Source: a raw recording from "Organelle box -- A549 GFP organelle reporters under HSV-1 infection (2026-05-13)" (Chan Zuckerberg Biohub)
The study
A collection of live A549 human lung adenocarcinoma cells, each well carrying one GFP-tagged organelle marker, either uninfected or infected with mCherry-tagged herpes simplex virus 1 at MOI 3, made to record organelles and cell state over time.

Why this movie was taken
It is one of 9 uninfected control fields (well A2) with GFP-tagged GOLGA2, a Golgi apparatus marker; 16 infected fields (well B2) share the marker and display settings. Four panels of one field: top left, GFP-GOLGA2 (maximum projection, which may not span the cells' whole depth); top right, label-free phase reconstructed from brightfield, one plane; bottom left, the virus's mCherry channel, one plane, no virus expected here; bottom right, Hoechst (DNA), one plane. Spinning-disk confocal, 0.352 µm per pixel. Eight frames, 3 h apart, from 0 to 21 h after virus was added to the infected wells. Cells can move, divide or detach unseen between frames. Contrast is fixed; fluorescence is reduced in size, shown at gamma 0.7, and can saturate. Bleaching, drift and focus are uncorrected. Fields of one well may overlap and are not independent replicates. The field was not chosen for any event.

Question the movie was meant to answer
Without virus, do the Golgi marker's distribution and brightness, the cells and their nuclei change over 21 h, and if so how?

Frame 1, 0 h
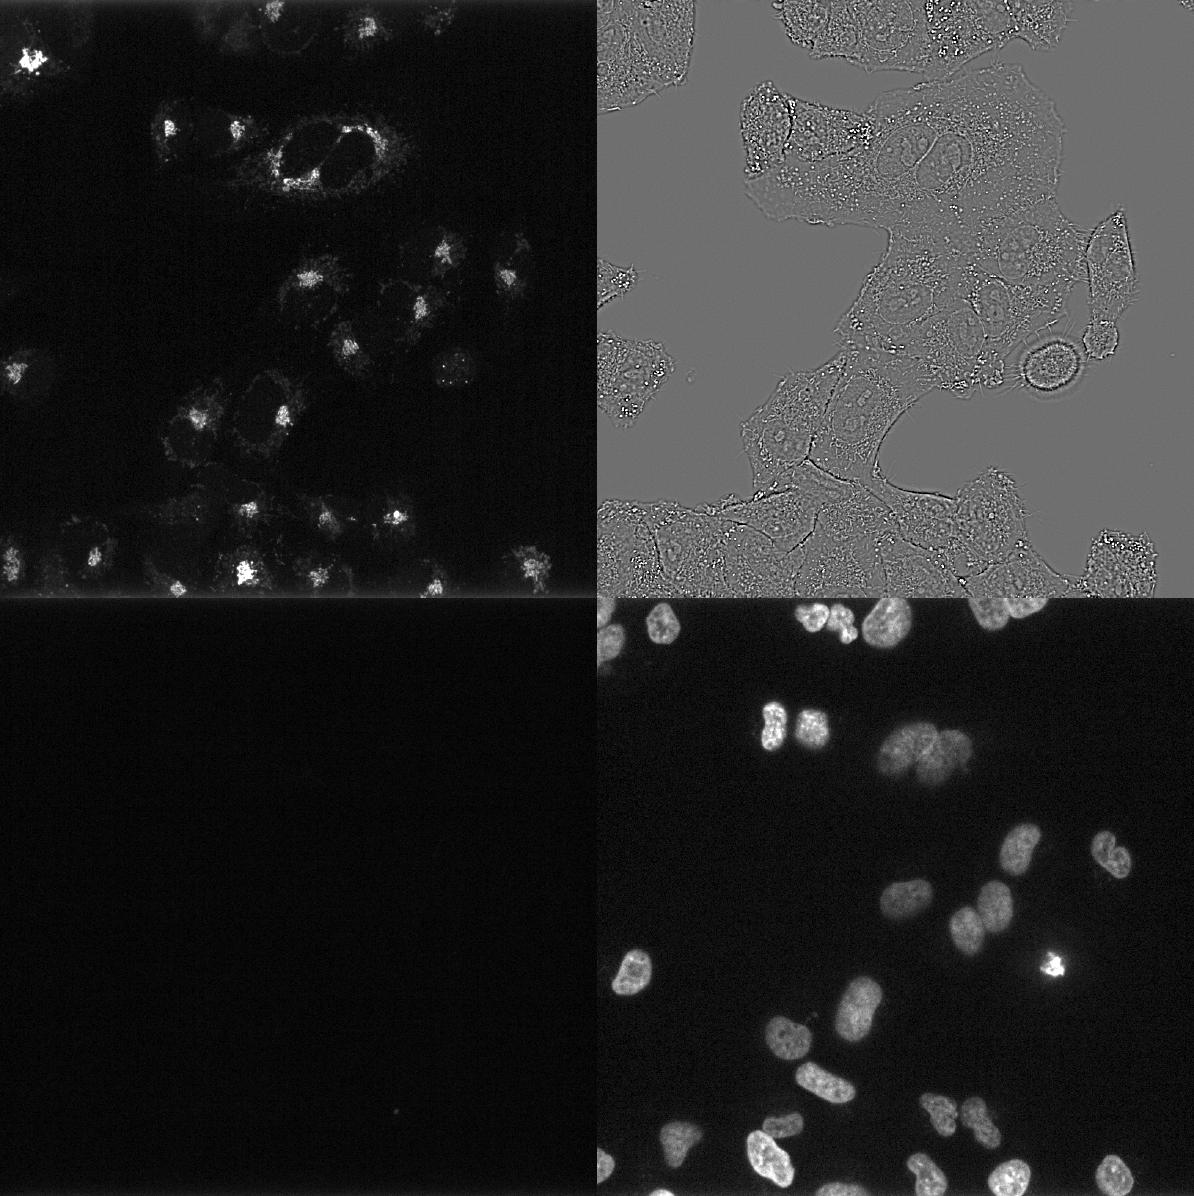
These are A549 lung adenocarcinoma cells, epithelial cells growing as flat islands with open space still to spread into. GOLGA2 (GM130) is a matrix protein on the cis-Golgi, where it helps tether vesicles arriving from the ER and link stacks into a ribbon. In interphase, dynein gathers that ribbon along microtubules near the centrosome. In other cells the ribbon is unlinked into stacks during G2, then CDK1 phosphorylates GM130 and other Golgi proteins at mitotic onset and the stacks disassemble (PMC9263219). HSV-1 is known to fragment the Golgi very late in infection (PMC7948757), so this uninfected field shows how much change growth, division and crowding cause on their own.

At 0 h most cells have an intact Golgi, a compact GOLGA2 cluster beside one face of the nucleus. Brightness differs between cells, probably reflecting expression level. One large cell appears binucleate, with two abutting, pale nuclei ringed by an extended Golgi; failed cytokinesis is a likely origin, though two closely apposed cells are possible. One cell has rounded up but stays anchored by thin retraction fibres, and holds compact, irregular, very bright DNA with only faint scattered GOLGA2 puncta, which fits mitosis with a disassembled Golgi; a dying cell remains possible until its fate is seen. Several nuclei are lobed or indented. The mCherry channel is empty except for one small speck lying on a bright GFP dot, probably autofluorescence or debris.

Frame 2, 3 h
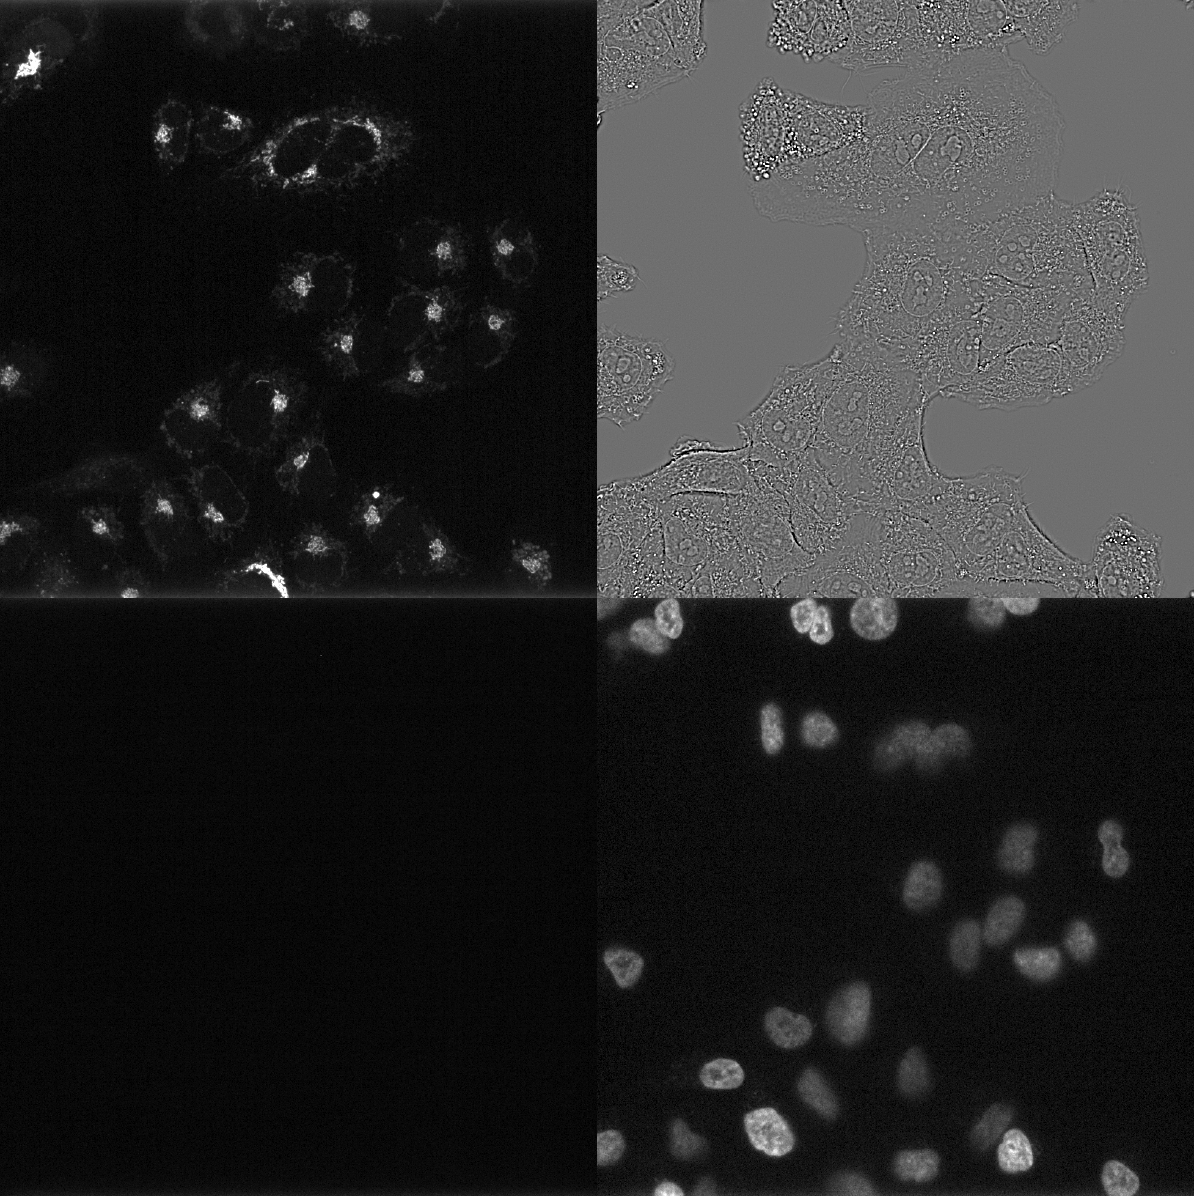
The rounded cell has almost certainly divided, which supports mitosis over death. Its very bright, compact DNA is gone, and two smaller nuclei now lie near its former position in flattened cells joined to the island's edge. The division itself fell between frames, so the pairing is inferred. Each probable daughter has one compact GOLGA2 cluster beside its nucleus, where the rounded cell had only faint puncta. So the Golgi can disperse and reassemble within about 3 h without virus, probably as CDK1 activity falls, GM130 is dephosphorylated and dynein gathers the fused stacks.

The other cells mostly keep a juxtanuclear Golgi while they migrate: one has moved into the gap at the edge of the lower island, carrying its Golgi with it. The large binucleate cell keeps its extended perinuclear ring, so that layout is stable in it. A very bright GOLGA2 arc now curves around a nucleus at the lower edge that had an equally bright, more compact cluster beside it at 0 h, so this strong expressor has probably drawn its Golgi out rather than just arrived; the cell is cut off, and a neighbour entering remains possible. Many nuclei look dimmer and blurred, so focus or bleaching prevents reading this as DNA loss. mCherry is empty.

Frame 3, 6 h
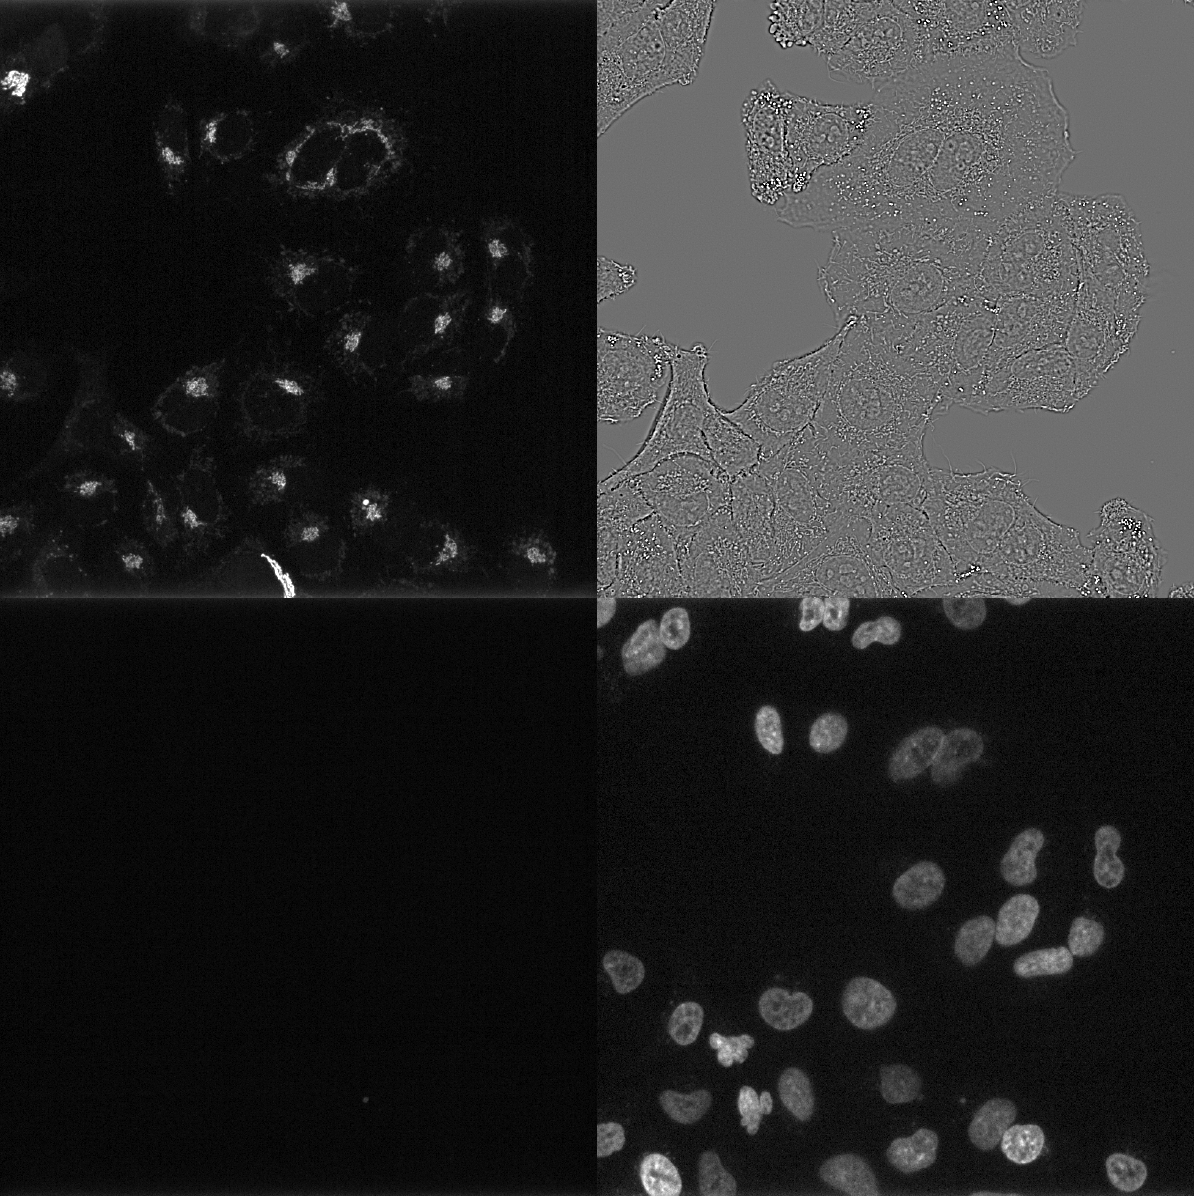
A second division has probably occurred, and its nuclei look abnormal. The large, bright nucleus in the lower-left island, probably in G2, is gone. Near its place lie two small, bright, deeply lobed nuclei in neighbouring cells. Their pairing and matching shape suggest sisters in early G1 whose envelopes re-formed around poorly gathered or lagging chromosomes; apoptotic fragmentation is less likely because both cells remain attached. One has a compact juxtanuclear GOLGA2 cluster, while the other's is fainter and drawn out along the nucleus, perhaps still reassembling.

Nearby, a cell with weak, diffuse GOLGA2 has migrated outward and stretched to meet the cell across the gap. Other Golgi stay compact, and the binucleate cell keeps its ring around two now clearly resolved nuclei. Nuclear texture has returned, so focus probably explains most of the blur at 3 h, but the Hoechst signal stays well below its 0 h level, as bleaching or dye loss could cause. The mCherry speck of 0 h, absent at 3 h, is back on the same bright GFP dot with a faint Hoechst speck, so it drops in and out of the single plane and suggests an autofluorescent granule or debris rather than virus.

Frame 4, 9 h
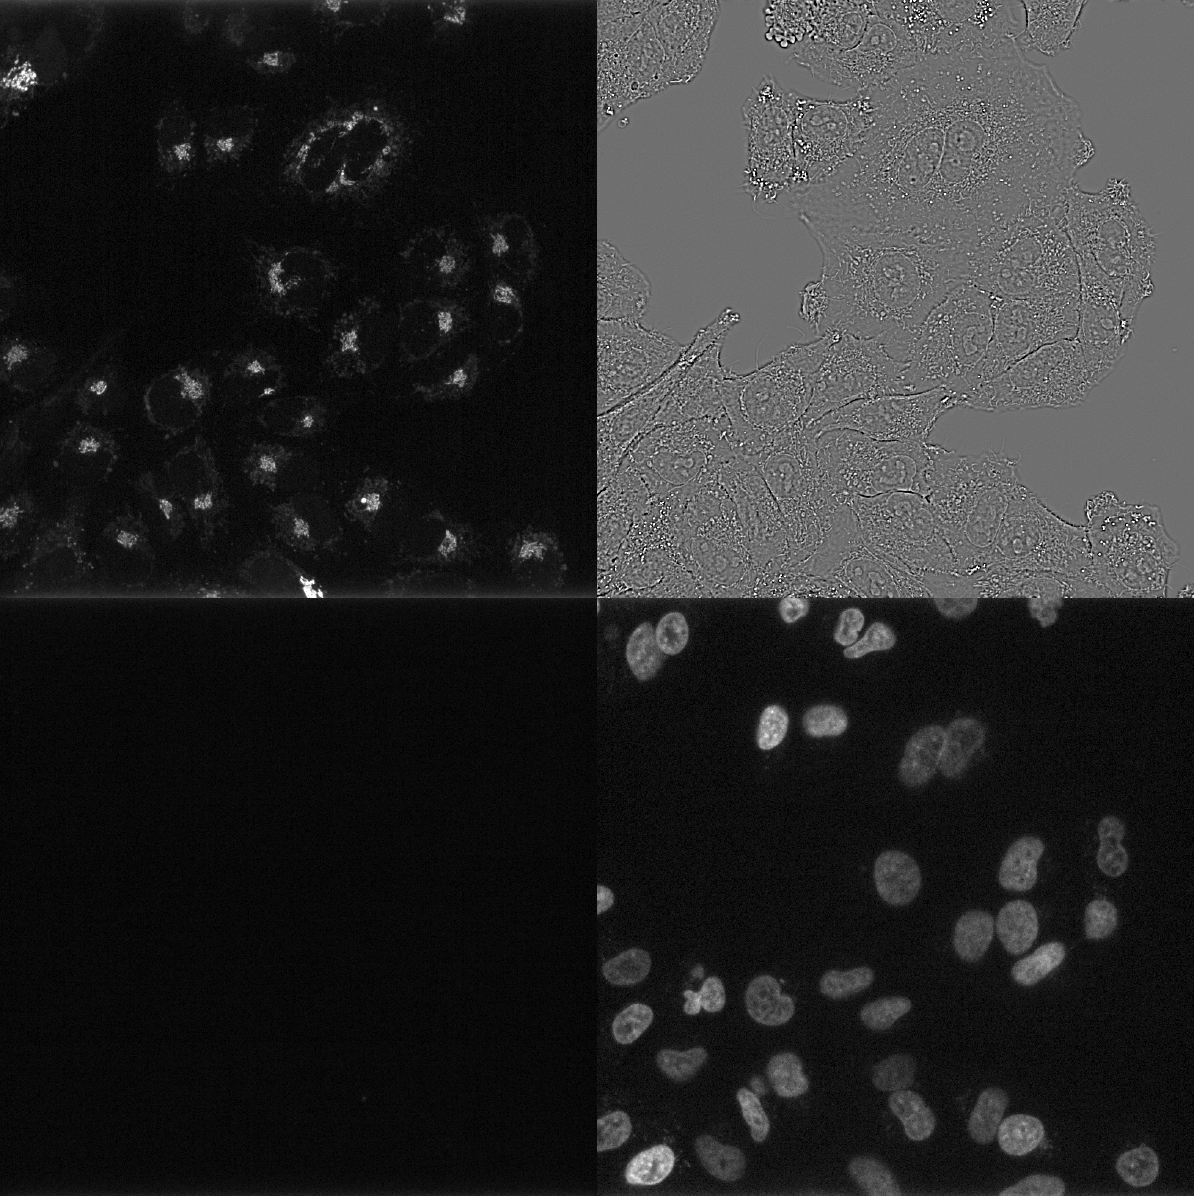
A third division has very probably finished, and this one looks orderly. The large round nucleus in the middle of the lower island has been replaced by two smaller, similar, smooth nuclei, each in a flattened cell. Each probable daughter already has a compact juxtanuclear GOLGA2 cluster, one with a small separate piece beside it, perhaps a fragment not yet joined to the ribbon. The Golgi has again been shared and gathered within 3 h.

The two abnormal sisters are still attached, and their nuclei have partly smoothed out as the chromatin decondenses. One keeps two lobes with a small Hoechst body nearby, and the other is now elongated with a small body beside it. These are probably micronuclei from missegregated chromosomes, which strengthens the mitotic-error reading over apoptosis. Both Golgi are now compact, including the one drawn out at 6 h, so Golgi reassembly went ahead despite the nuclear defects.

The binucleate cell keeps its Golgi ring. mCherry stays empty apart from the same speck, now fainter.

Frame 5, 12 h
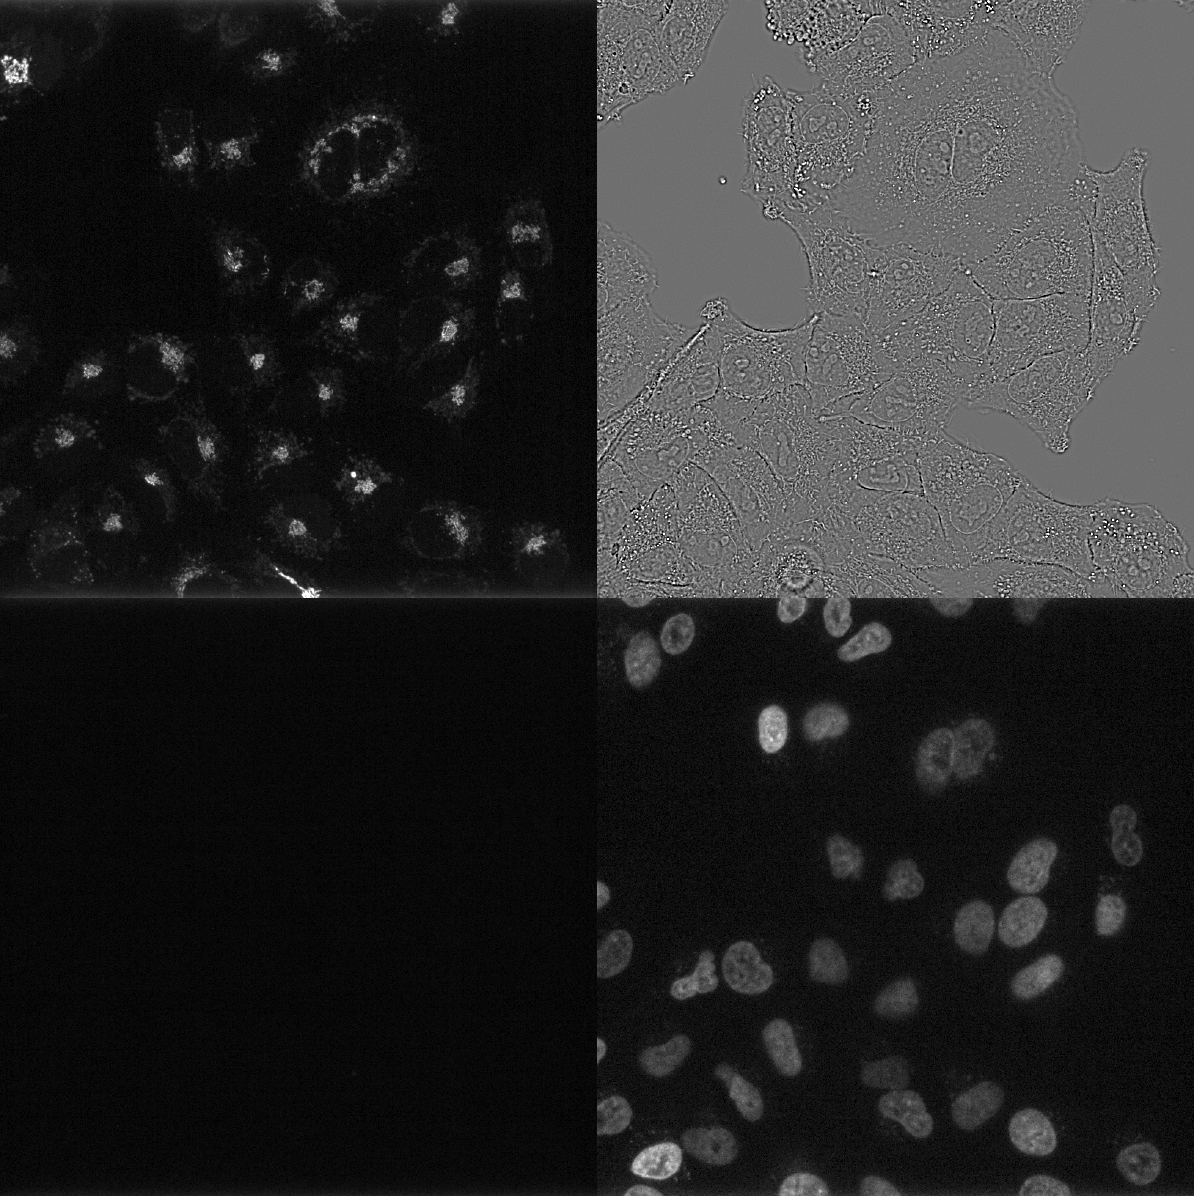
A fourth division has very probably been completed. The large cell bridging the upper and lower islands, which had one big round nucleus at 9 h, has been replaced by two flat neighbouring cells with smaller, slightly angular nuclei. Each has a compact juxtanuclear GOLGA2 cluster, so both probably inherited Golgi material and regathered it within 3 h. Mitosis itself again fell between frames.

The third division's probable daughters have moved apart. The separate GOLGA2 piece beside one Golgi is no longer distinct, consistent with it joining the ribbon.

The abnormal sisters survive with misshapen nuclei: one is lobed and bent, the other tapered. Their small Hoechst bodies no longer stand apart, so they may lie against the nuclei or outside the single plane; the micronucleus reading remains tentative. Both Golgi stay compact.

The binucleate cell keeps its Golgi ring, now dimmer and less continuous than at 0 h, with a thin strand still running between its nuclei as before. mCherry remains empty apart from a barely visible trace of the earlier speck.

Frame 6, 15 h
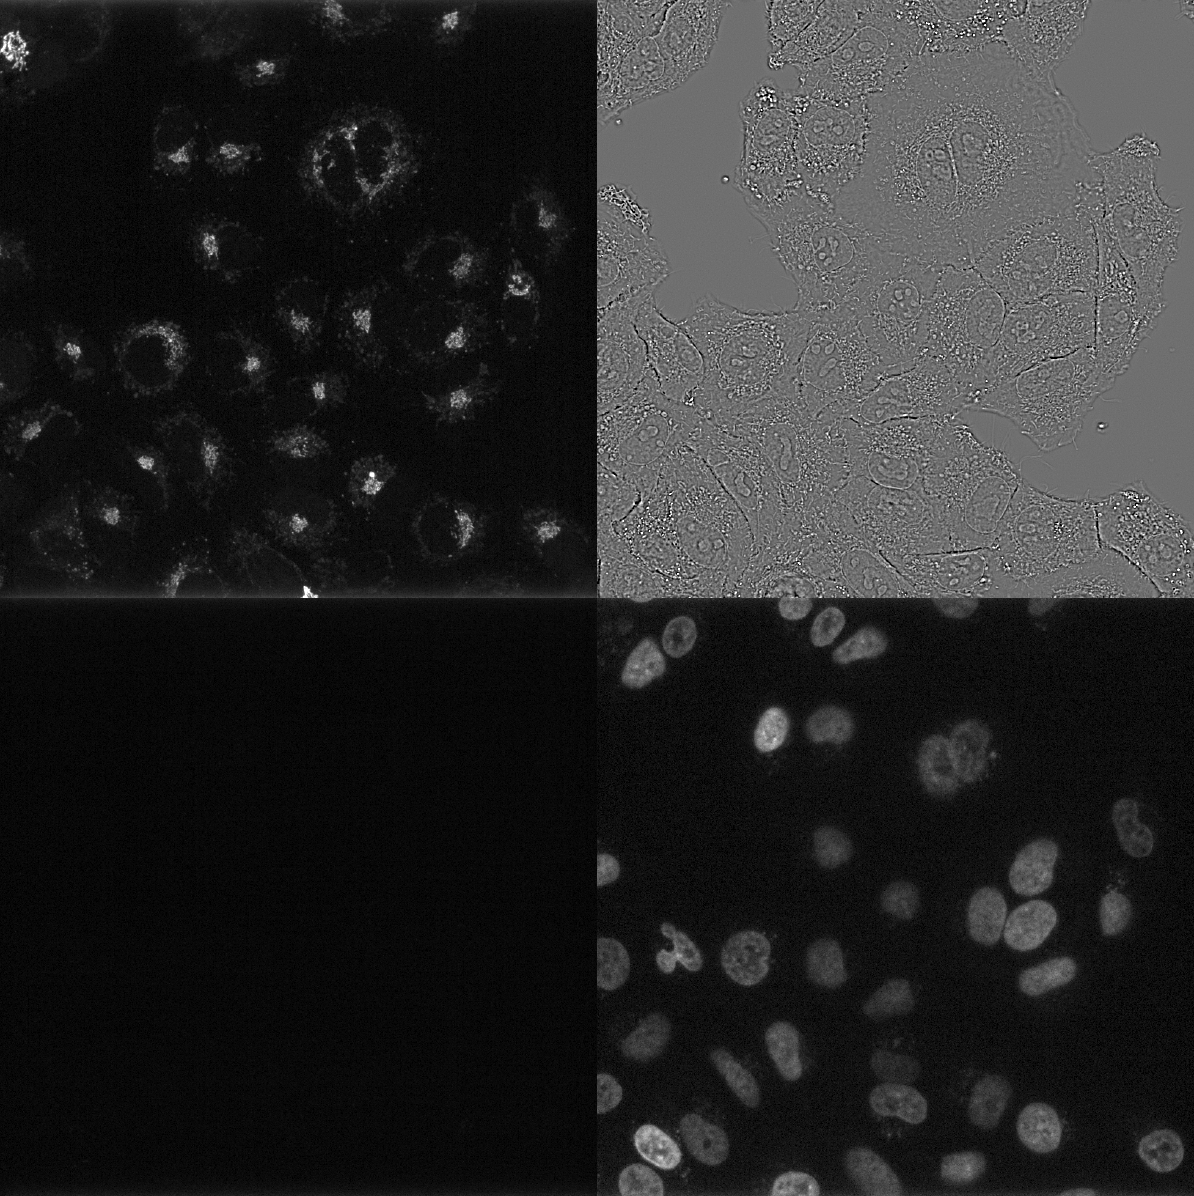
No cell clearly divides in this interval, but one Golgi changes its layout. In the lower island, a cell with a large nucleus has spread its GOLGA2 from a mostly one-sided cluster into a near-ring, still densest on its original side, while its nucleus has become rounder. This may be the ribbon loosening in G2, as known before mitosis in other cells, but flattening could do the same; rounding up next would favour G2.

The fourth division's probable daughters have moved apart, and one now holds its compact Golgi on the side facing the open gap, consistent with the centrosome and Golgi turning toward a free edge. At the right margin, a dumbbell-shaped nucleus has become kidney-shaped, with its Golgi in the hollow.

Of the abnormal sisters, one nucleus is more deeply lobed and the other smoothly elongated, yet both cells survive with compact Golgi. The binucleate cell's GOLGA2 is now more concentrated between and below its nuclei. mCherry stays empty.

